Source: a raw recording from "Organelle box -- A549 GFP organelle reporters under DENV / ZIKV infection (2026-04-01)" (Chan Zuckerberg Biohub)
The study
Live A549 human lung adenocarcinoma cells, each well carrying one GFP-tagged organelle marker (SEC61B, TOMM20, EEA1 or CLTA), were imaged in 3D every 6 h on a spinning-disk confocal, in wells left uninfected or infected with Dengue or Zika virus.

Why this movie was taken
It is one field of many in a systematic collection pairing organelle reporters with label-free imaging across infection conditions; it was not chosen for what it shows. It comes from Dengue well D3. Left panel: GFP-tagged CLTA, a marker for clathrin-coated vesicles, as a maximum projection that may not span the whole cell depth, gamma 0.7, brightest parts may saturate. Right panel: label-free phase of the same field, one plane, reconstructed from brightfield. There are 4 frames, at 0, 6, 12 and 18 h after the first frame; filming began a few hours after virus was added, exact delay and dose not given. Scale 0.352 µm per pixel. No channel reports which cells are infected. Cells can move, divide or detach unseen between frames; bleaching, drift and focus are uncorrected. Uninfected and Zika fields with the same marker and fixed contrast exist for comparison.

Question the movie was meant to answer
Do the distribution and brightness of CLTA-GFP, and the appearance and number of the cells, change over 18 h in a Dengue-infected well, or do they stay the same?

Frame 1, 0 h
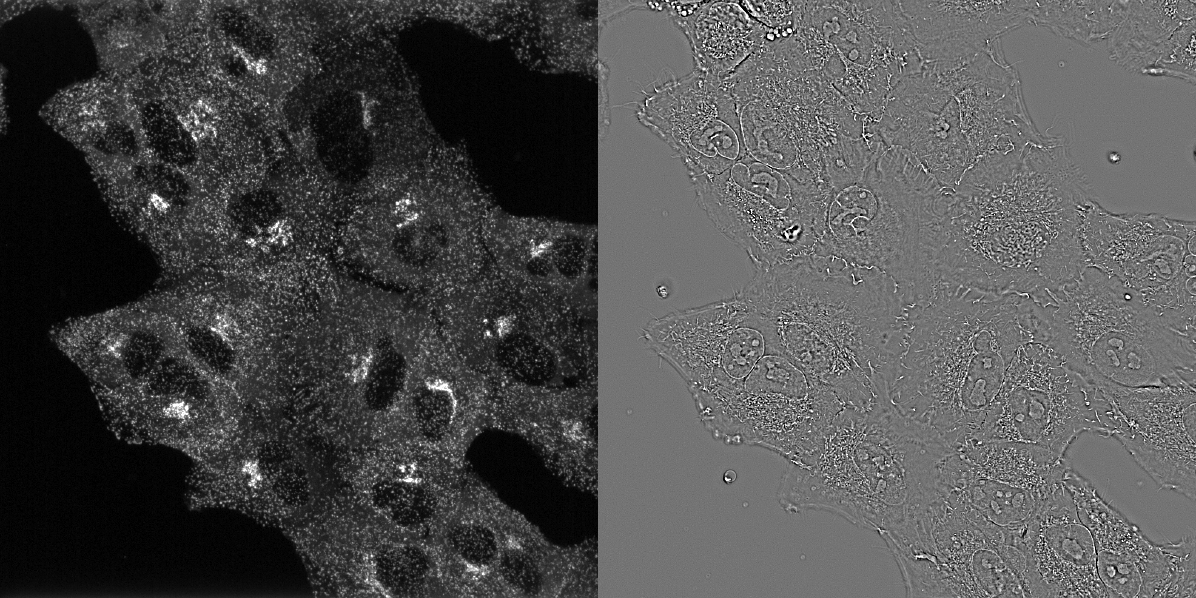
These A549 lung epithelial cells are running two clathrin pathways at once, both reported by CLTA-GFP, the tagged clathrin light chain A. At the plasma membrane, clathrin coats bud cargo inward, and the fine puncta scattered across every cell are probably mostly these pits and vesicles, with some coated endosomes. Beside most nuclei, a brighter, compact cluster probably marks the trans-Golgi network and nearby recycling endosomes, where clathrin helps sort cargo toward endosomes and lysosomes. Diffuse haze between puncta fits unassembled clathrin; nuclei exclude it, and dots over them likely lie in membrane above or below, merged by projection.

Dengue touches this system: in other work it commonly enters by clathrin-mediated endocytosis [PMC2592694], although in A549 blocking that route raised the yield of one DENV-3 strain [PMC4607419]. It replicates on ER membranes and matures through the Golgi. Filming starts hours after virus addition, so much of the first entry has probably passed; the movie tests later effects on clathrin organisation and cell survival.

Most cells look healthy. They lie flat in a patchy sheet with cell-free gaps, keep spread edges and contacts, and show clear nuclei with nucleoli and granular cytoplasm. At the upper edge, two thick, granular neighbours fringed with bead-like blebs show hazy CLTA and only weak clusters; they may be respreading after division or stressed. One large-nucleus cell has dimmer, sparser CLTA, possibly lower expression. Which cells are infected is unknown.

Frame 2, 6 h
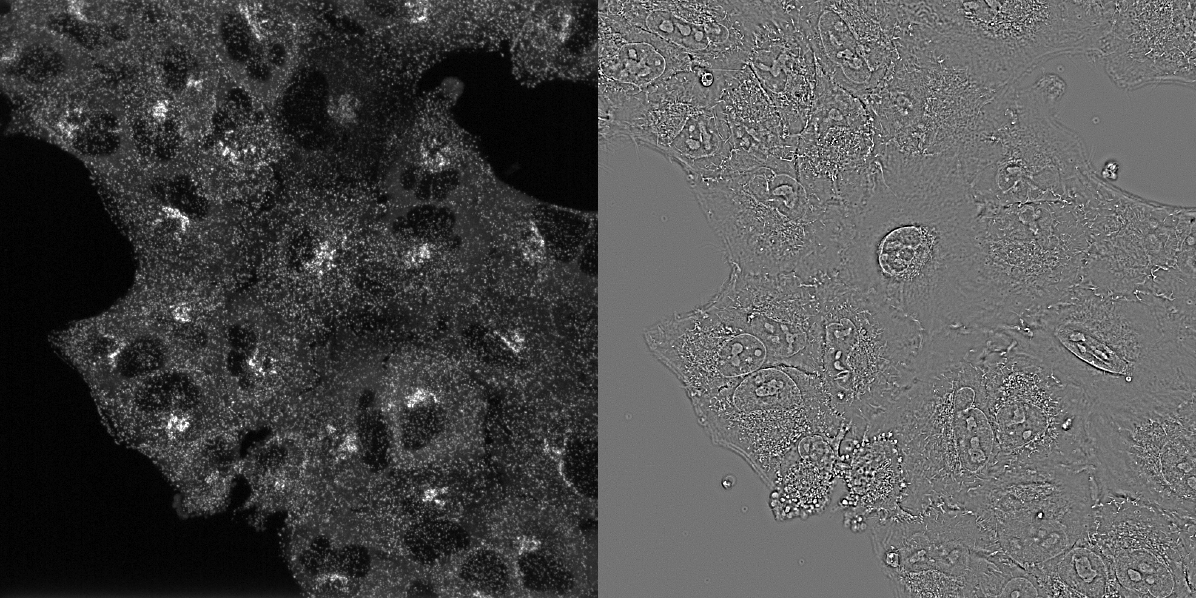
The sheet has kept both clathrin pathways running while its cells crawled and spread, from about 68% to 76% of the field. Cells now cover the small gap near the lower right margin and part of the open area beside the upper left edge, though immigration and division could both contribute. Surface puncta remain as dense as before and most nuclei still have a CLTA cluster beside them, so neither endocytic coats nor the trans-Golgi pool has visibly collapsed. One crescent-shaped cluster has become more compact, and a few others look looser; Golgi remodelling or altered viewing angle could explain either.

Where the bead-fringed pair stood at the upper edge, flat cells with clear nuclei now lie, so those cells probably respread rather than died. A similar pair has appeared at the lower left edge, where one flat cell with a single cluster lay before: two small, adjacent cells with coarse granules, bleb-like margins and weak perinuclear CLTA. They may be daughters respreading after division, when the Golgi is still reassembling, or stressed cells beginning to retract; the first pair's fate favours respreading. Two sharply outlined nuclei elsewhere may be compacting or simply sit higher in thicker cells. None of this identifies infection.

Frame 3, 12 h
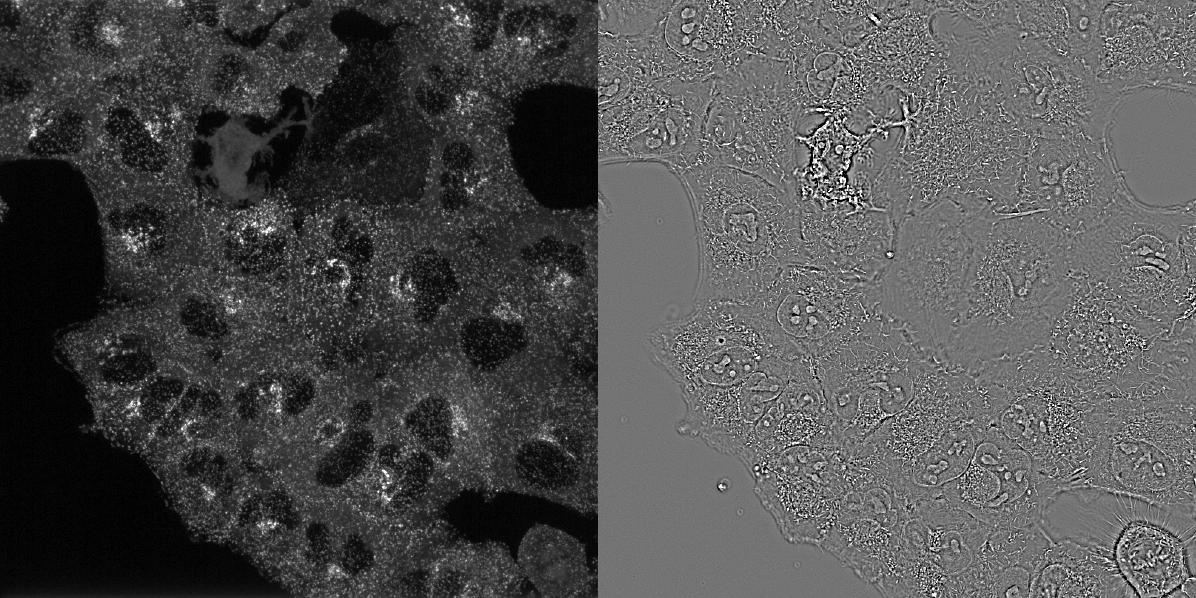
One cell inside the sheet is dying or already dead, while its neighbours keep their surface puncta. It has shrunk from them into a crumpled body on branched retraction fibres, and its CLTA has become smooth haze without puncta, a perinuclear cluster or a clear nuclear shadow. Coats have probably disassembled and the nuclear barrier failed. Dengue injury, ordinary cell death and light stress could all cause this.

Across the sheet, perinuclear clusters have weakened: those more than twice as bright as the typical cell signal have shrunk by about half, to 0.6% of the cell area, while puncta stay about as dense. In three uninfected fields the same measure fell less over this interval. Clathrin may be leaving the trans-Golgi pool or that pool may be scattering.

Near the lower right edge, another cell has rounded up on radiating retraction fibres, opening a gap. It keeps many CLTA puncta, mostly faint, over haze, with no nuclear shadow and coarse rods in its middle. This favours mitosis, when clathrin endocytosis shuts down in early stages [PMC3924242], but early detachment remains possible.

The upper right gap is nearly enclosed. The blebbing pair at the lower left edge has given way to flat cells with CLTA puncta and several small nuclei, which favours respreading after division over death. The large dim cell remains dim, consistent with low expression.

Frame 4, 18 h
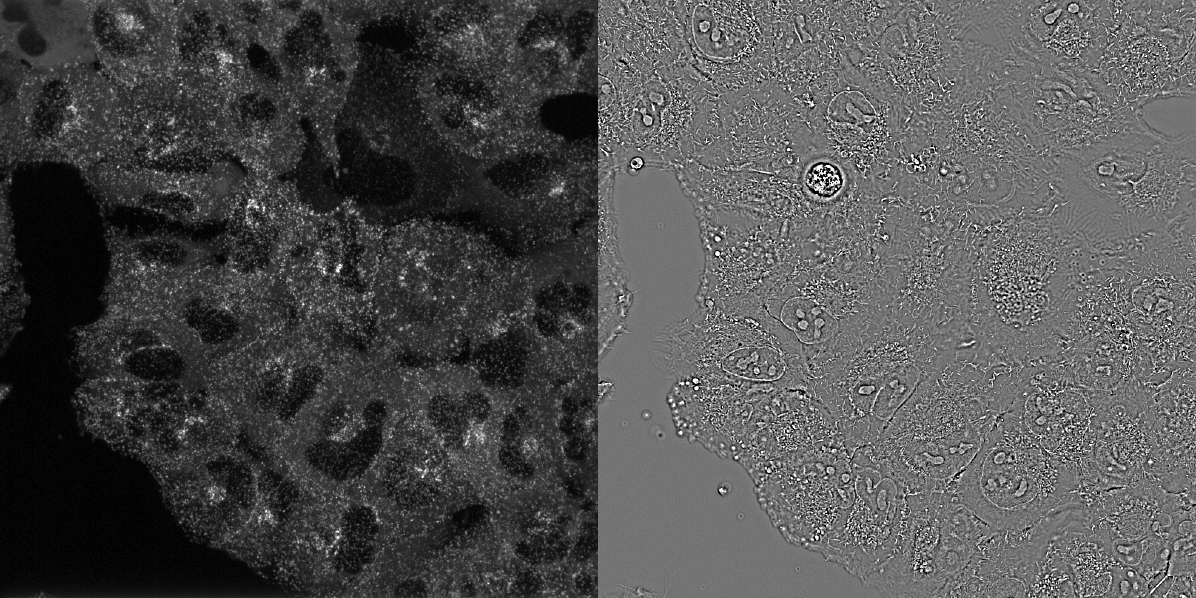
The sheet has largely closed over its losses and keeps dense surface coats, but its trans-Golgi clathrin pool has weakened again. Neighbours now cover most of the space left by the crumpled dying cell; a round, dark-granular body nearby coincides with a patch of smooth CLTA haze like that cell's, so it is probably its remnant. Cells also fill the lower-right gap where one had rounded up, but six hours hides whether that cell divided and respread or detached. The upper-right gap has shrunk further.

A new abnormality has appeared in the upper-left corner: a spread cell shows even CLTA haze with almost no puncta and no cluster, around sharp, round nuclear shadows. Its clathrin has probably come off membranes while the nuclear barrier still holds, perhaps before death; a cell that moved in with such a pattern is possible.

Near the centre, one cell has lost its clear nuclear shadow and compact CLTA cluster. Scattered bright patches and dense coarse granules now occupy its middle, while surface puncta persist. Golgi dispersal with vacuolation, early mitosis, or cytoplasm piled over the nucleus could explain this. Along the free lower-left margin, cells carry many small blebs or vesicles, suggesting mild stress or active edge remodelling.

Bright perinuclear clusters now fill about 0.3% of the cell area, half the 12 h value; three uninfected fields keep 0.8 to 1.1%. Bleaching or focus alone is therefore an unlikely cause, and Dengue is a candidate, but infected cells are unmarked. The large dim cell remains dim.

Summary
These A549 cells use clathrin at the plasma membrane to take up cargo and around the trans-Golgi and endosomes to sort it. CLTA-GFP reports both as scattered puncta and perinuclear clusters. At 0 h, a patchy, mostly healthy-looking sheet had dense puncta and compact clusters, with one blebbing pair at its upper edge. By 6 h, that pair had been replaced by flat cells, and a similar pair had appeared at the lower-left edge; flat cells there at 12 h favour respreading after division. At 12 h, one cell had shrivelled on retraction fibres with its CLTA reduced to smooth haze, and another had rounded up near the lower-right edge, probably in mitosis. By 18 h, neighbours had covered most of both places, leaving a round granular body with CLTA haze near the first, probably its remnant. A spread cell in the upper-left corner now also showed smooth haze with almost no puncta, and one central cell had lost its nuclear shadow. Puncta persisted in most cells throughout, but perinuclear clusters weakened at 12 and 18 h. Overall, the sheet kept growing while its perinuclear clathrin declined.

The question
Both things change. The cells multiply or move in: they cover about 68% of the field at 0 h and 81% at 18 h, and detected nuclear shadows rise from about 23 to roughly 34, within the range of three uninfected fields (20 to 25, rising to 30 to 39). Most keep a spread form, and one clear death is not widespread killing. Puncta stay about equally dense and lose about a fifth of their contrast, as in uninfected fields, so bleaching or focus probably explains that part. Perinuclear clusters change more: those above twice the typical cell signal fall from 1.6% of the cell area to 0.3%. Two other Dengue fields end at 0.3 to 0.4%, but the uninfected fields keep 0.8 to 1.1% from similar starts. This associates cluster loss with Dengue wells. It does not prove that infection causes it: there are two wells per condition, fields within a well are not independent, and infected cells are unmarked. The Zika field was not compared.

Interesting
1. Perinuclear clathrin declines more in Dengue fields than in uninfected ones. In other cell lines, Dengue and Zika disperse the cis-Golgi marker GM130 by 48 h [PMC8648732], so Golgi dispersal is a reasonable guess; loss of clathrin from an intact Golgi would look similar. Confidence is moderate for the difference, low for the cause. Co-stain TGN46 and Dengue envelope protein, with more wells.

2. Smooth CLTA haze without puncta appears in the dying cell at 12 h and in a spread corner cell at 18 h. A search for such patches also found them in one other Dengue field at 18 h, but in none of three uninfected fields. Coats may disassemble before the cell shrinks, because the corner cell still excludes CLTA from its nuclei. The rounded cell at 12 h differs, since it keeps faint puncta. Confidence is high for the haze, low for its link to infection. Image every few minutes with DNA and membrane-permeability dyes.

3. The central granular cell at 18 h may be vacuolated, mitotic or simply have cytoplasm piled over its nucleus. A nearby cell at 0 h had similar granules yet kept a CLTA nuclear shadow and cluster, so granules alone do not show damage. Confidence is low. DNA, lysosome and double-stranded RNA stains would separate these explanations.

